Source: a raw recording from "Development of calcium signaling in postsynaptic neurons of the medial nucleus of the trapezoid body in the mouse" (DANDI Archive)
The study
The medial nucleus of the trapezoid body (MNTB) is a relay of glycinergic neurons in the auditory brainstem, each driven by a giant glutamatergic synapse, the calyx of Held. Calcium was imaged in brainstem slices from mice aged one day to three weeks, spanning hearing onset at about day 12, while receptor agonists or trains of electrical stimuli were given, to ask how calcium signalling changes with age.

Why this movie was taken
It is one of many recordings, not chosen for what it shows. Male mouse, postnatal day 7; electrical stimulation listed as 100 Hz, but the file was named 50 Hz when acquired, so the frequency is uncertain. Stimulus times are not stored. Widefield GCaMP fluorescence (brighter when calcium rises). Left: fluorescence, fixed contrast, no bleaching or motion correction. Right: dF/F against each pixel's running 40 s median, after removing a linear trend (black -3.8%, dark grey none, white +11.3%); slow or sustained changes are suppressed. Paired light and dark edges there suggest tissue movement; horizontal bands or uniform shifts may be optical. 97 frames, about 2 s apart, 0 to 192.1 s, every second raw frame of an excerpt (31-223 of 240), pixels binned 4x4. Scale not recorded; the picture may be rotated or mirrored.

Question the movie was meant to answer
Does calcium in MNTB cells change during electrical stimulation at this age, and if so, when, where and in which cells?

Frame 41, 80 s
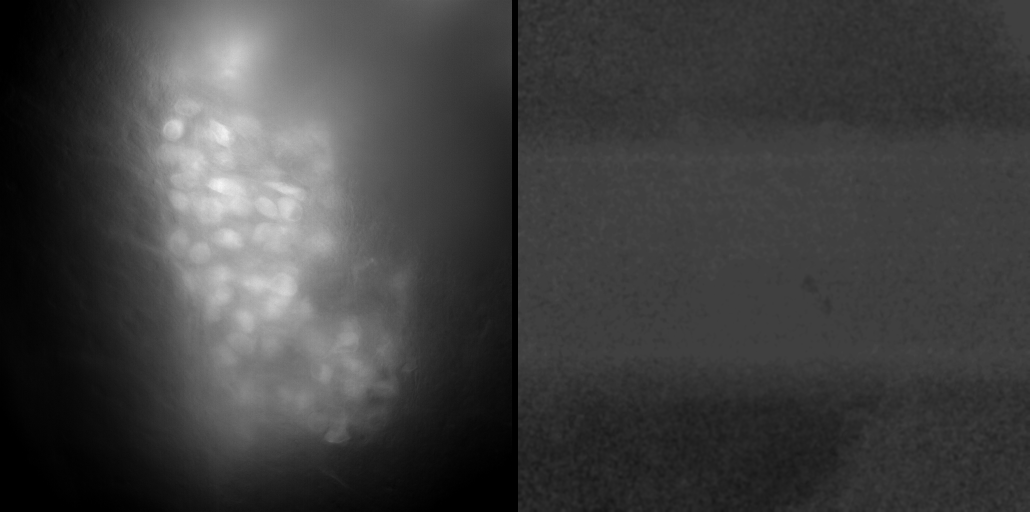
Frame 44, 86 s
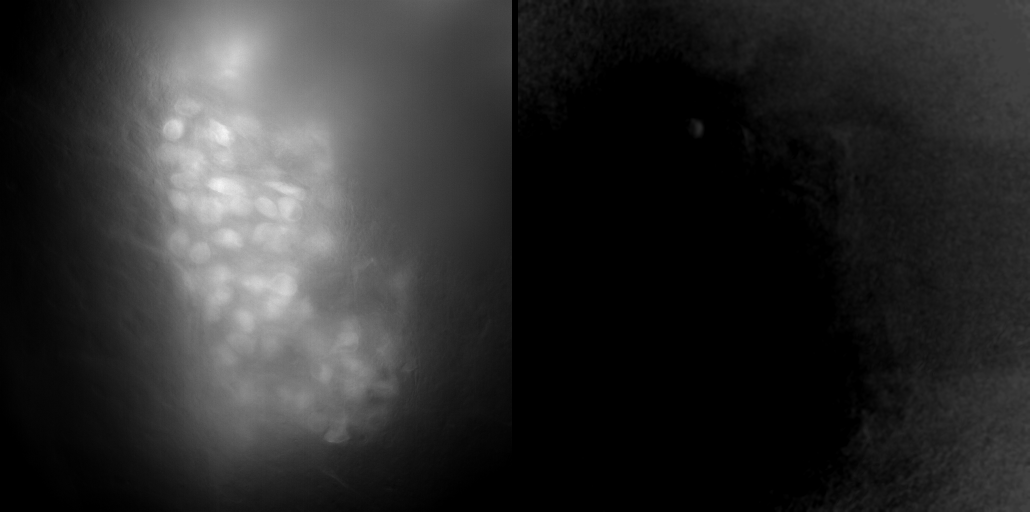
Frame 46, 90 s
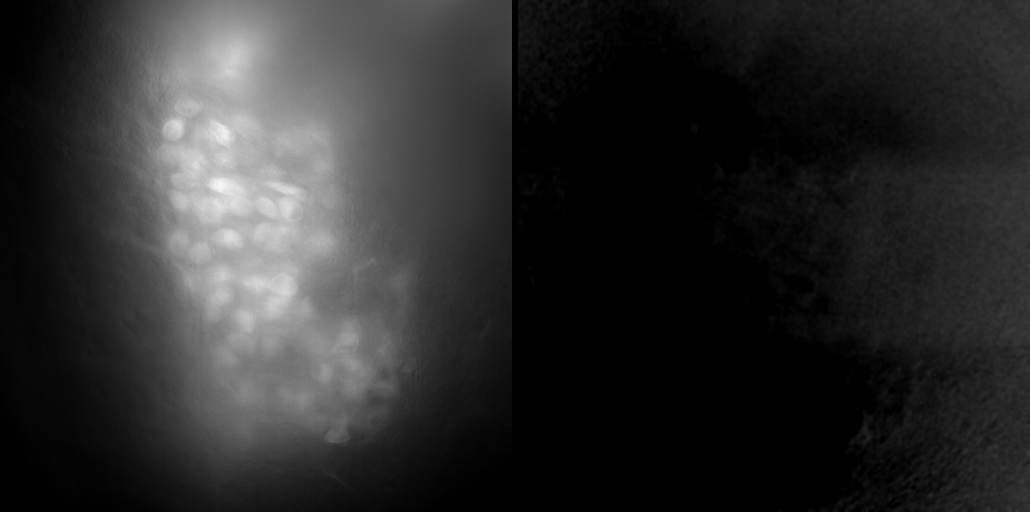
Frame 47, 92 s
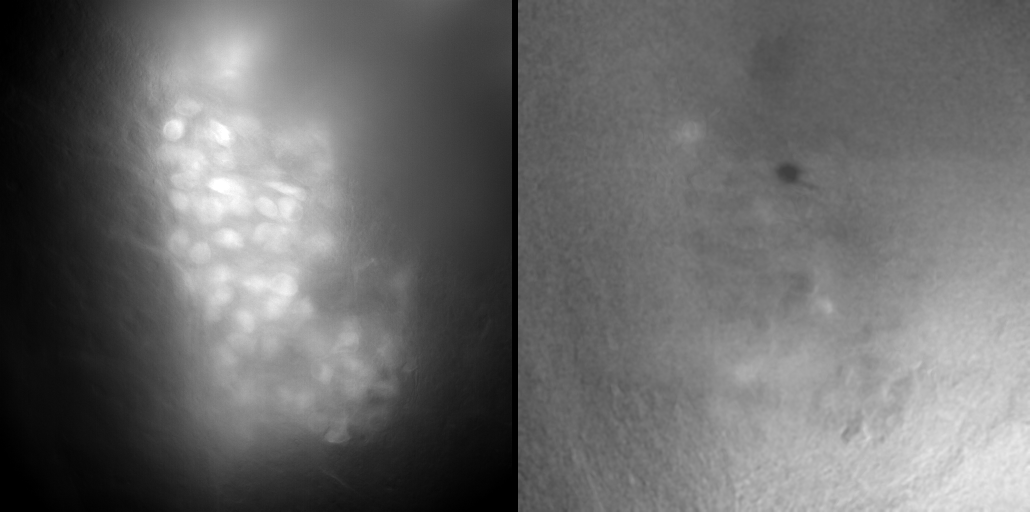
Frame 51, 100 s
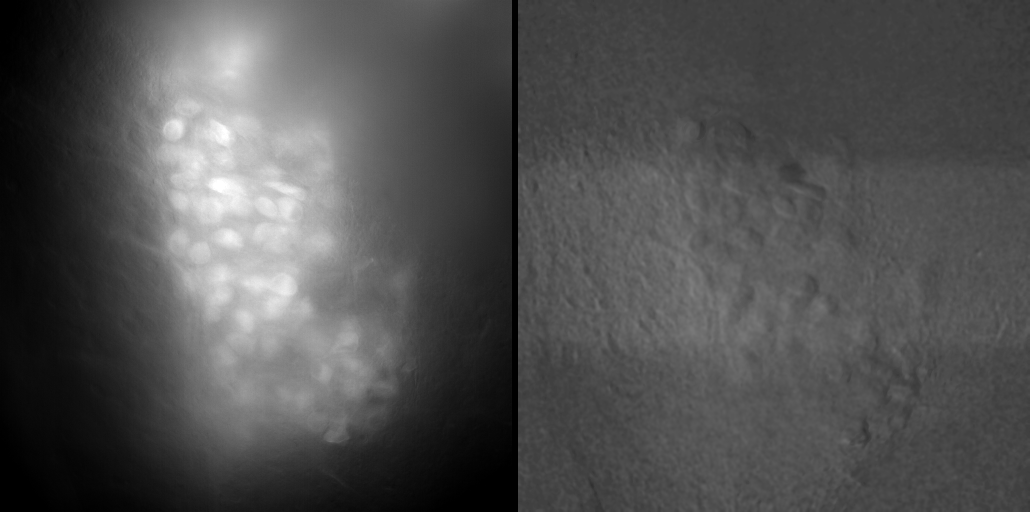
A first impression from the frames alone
One shared rise and fast fall, probably calcium driven by the calyces. Seen: the nucleus brightens from 92 s, peaks at 94 s about 12% above its earlier level and falls to about 7% by 100-104 s. One lower-middle soma peaks near 16% against 12% around it, before the widespread movement edges at 96 s. Known: P7 calyces can load MNTB neurons with calcium through NMDA receptors and voltage-gated channels. Inference: the fast part is an evoked somatic response on top of a light change. Other recordings in the series rising at 92-96 s support this. It is the only group event, but its true size is unknown.

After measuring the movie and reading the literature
Stimulated nucleus brightens briefly, atop a lamp step
At about 92 seconds a whole field of young auditory-brainstem tissue brightens by roughly 5% for about 15 seconds, very probably the calcium response to nerve stimulation that the study reports, and a simultaneous lamp step makes it look twice as large and longer lasting.

Two tests come first. The first reader said that an identical time course in cell-free tissue, or no soma excess, would refute a somatic response. Both came out largely against it: tissue far from any detected soma decays identically, and only 3 of 69 somata exceed controls. Receptor blockade and a stimulus log, needed to assign the calyx, cannot be had from these files. So the evoked rise stands, its somatic label is weak, and its calyceal cause is untested.

The observation itself holds. Fluorescence starts up at 90 s, peaks at 94 s about 11% above the preceding frames, and falls to 6-7% by 100-104 s. One lower-middle soma reaches about 16%, 4.1% beyond its surround, where cell-free spots reach at most 0.6%. The image shifts at most 0.2 pixel across the onset.

Part of the rise is lamp light. The lamp sat in a high state at 70-74 s with a characteristic pattern, and the plateau after the event has that pattern (r 0.96). Separating them gives a lamp step near 5.5% and a brief part of 5.7%. Other estimates run from 3.5 to 6.1%. The fit is poor at 92 s and no lamp monitor exists.

The brief part is very probably evoked calcium. In all six movies the scheduled times, 8 of 8, carry the largest rise outside the train windows, though one is weak and hardly falls. The same field, recorded without a lamp step, gives 8.1% with the same 3.9 s decay, and the same soma stands out. A three-train movie gives 1.3, 9.8 and 10.5%, a grading a lamp would not be expected to give. In raw units the brief part is about twice as large in somata as in distant tissue. Widefield blur from neuropil and deeper cells is my inference for the remainder.

The excerpt did not create this: the left panel shows single frames. Skipping every second frame may miss the peak, and clipping made one soma look unresponsive.

The phenomenon is the source paper's own. Its Fig. 5C caption and Table 3 report P7 responses of 9.7% at 50 Hz and 14.6% at 100 Hz, and it notes that non-calyceal inputs may drive the cells that do not fire. What remains is practical: normalising to the starting level in this file roughly doubles the peak and adds a false sustained phase. A few somata brighten slowly and lastingly, one before the train; damage or focus is the simplest reading.

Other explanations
1. Light change alone, including a light transient at the train (about 4%): for: a lamp step overlaps this event, and cell-free tissue shares the fast decay, which was one of the first reader's refutation criteria; against: raw-unit amplitude falls away from the nucleus, the evoked pattern is unlike the lamp pattern, amplitude is graded across three trains in rec_16244088, and a few somata exceed their surround in two recordings. 2. Movement or focus (about 1%): for: edges from 96 s and a 3% contrast dip; against: at most 0.2 px shift across onset. 3. Plateau is sustained calcium (about 10%): for: a few somata drift upward; against: r 0.96 with the lamp map, step down at frame 71, absent in rec_16244205. 4. Direct electrical excitation rather than synaptic drive (about 10% as a substantial part): not testable here, no blocker. 5. Glycinergic neuropil or out-of-focus cells dominate the signal (about 70% as the larger contributor): for: soma excess near zero in 66 of 69; this concerns source, not cause.

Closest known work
PMC13679670 (opened) is nearest: same preparation, age, indicator, stimulus and evoked rise, averaged over 8-12 cells per slice. What is left here is a caution, not biology: a lamp step separated from the response in one file, and the measured lack of soma-over-surround contrast. PMC13197447 (not opened; abstract opening): non-calyceal inputs add a steady depolarising conductance in MNTB neurons, relevant to which input drives the signal. PMC7674593 (not opened): review of mGluR modulation. No other hit in checks concerned evoked MNTB calcium.

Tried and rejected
Gamma 1.2 and linear decoding (slopes 0.74 and 0.86). Apparent non-responder (218,184) and (223,133): clipped in the left panel. Dark soma (271,171) in the right panel at 92-94 s: it does rise (about 9%) but later stays bright, lifting its 40 s median. Local event-map similarity between the two same-field movies (r 0.29) is no better than null frames (0.27). Per-cell correlation between them (r 0.45, Spearman 0.28, n 67) rests mostly on one soma, and other top somata do not match, e.g. (233,338): +2.4% there, -0.2% here. Soma excess in rec_16244206 is uninformative because its controls reach 7.9%. Most somata in the other movies also have negative median excess. Projection, averaging and excerpt: the left panel is single frames binned 4x4, so no projection or running median made the rise; taking every second raw frame can miss the true peak and onset, and binning plus widefield blur can hide soma contrast. The right panel's black field before 92 s is its running median reacting to the later high level.

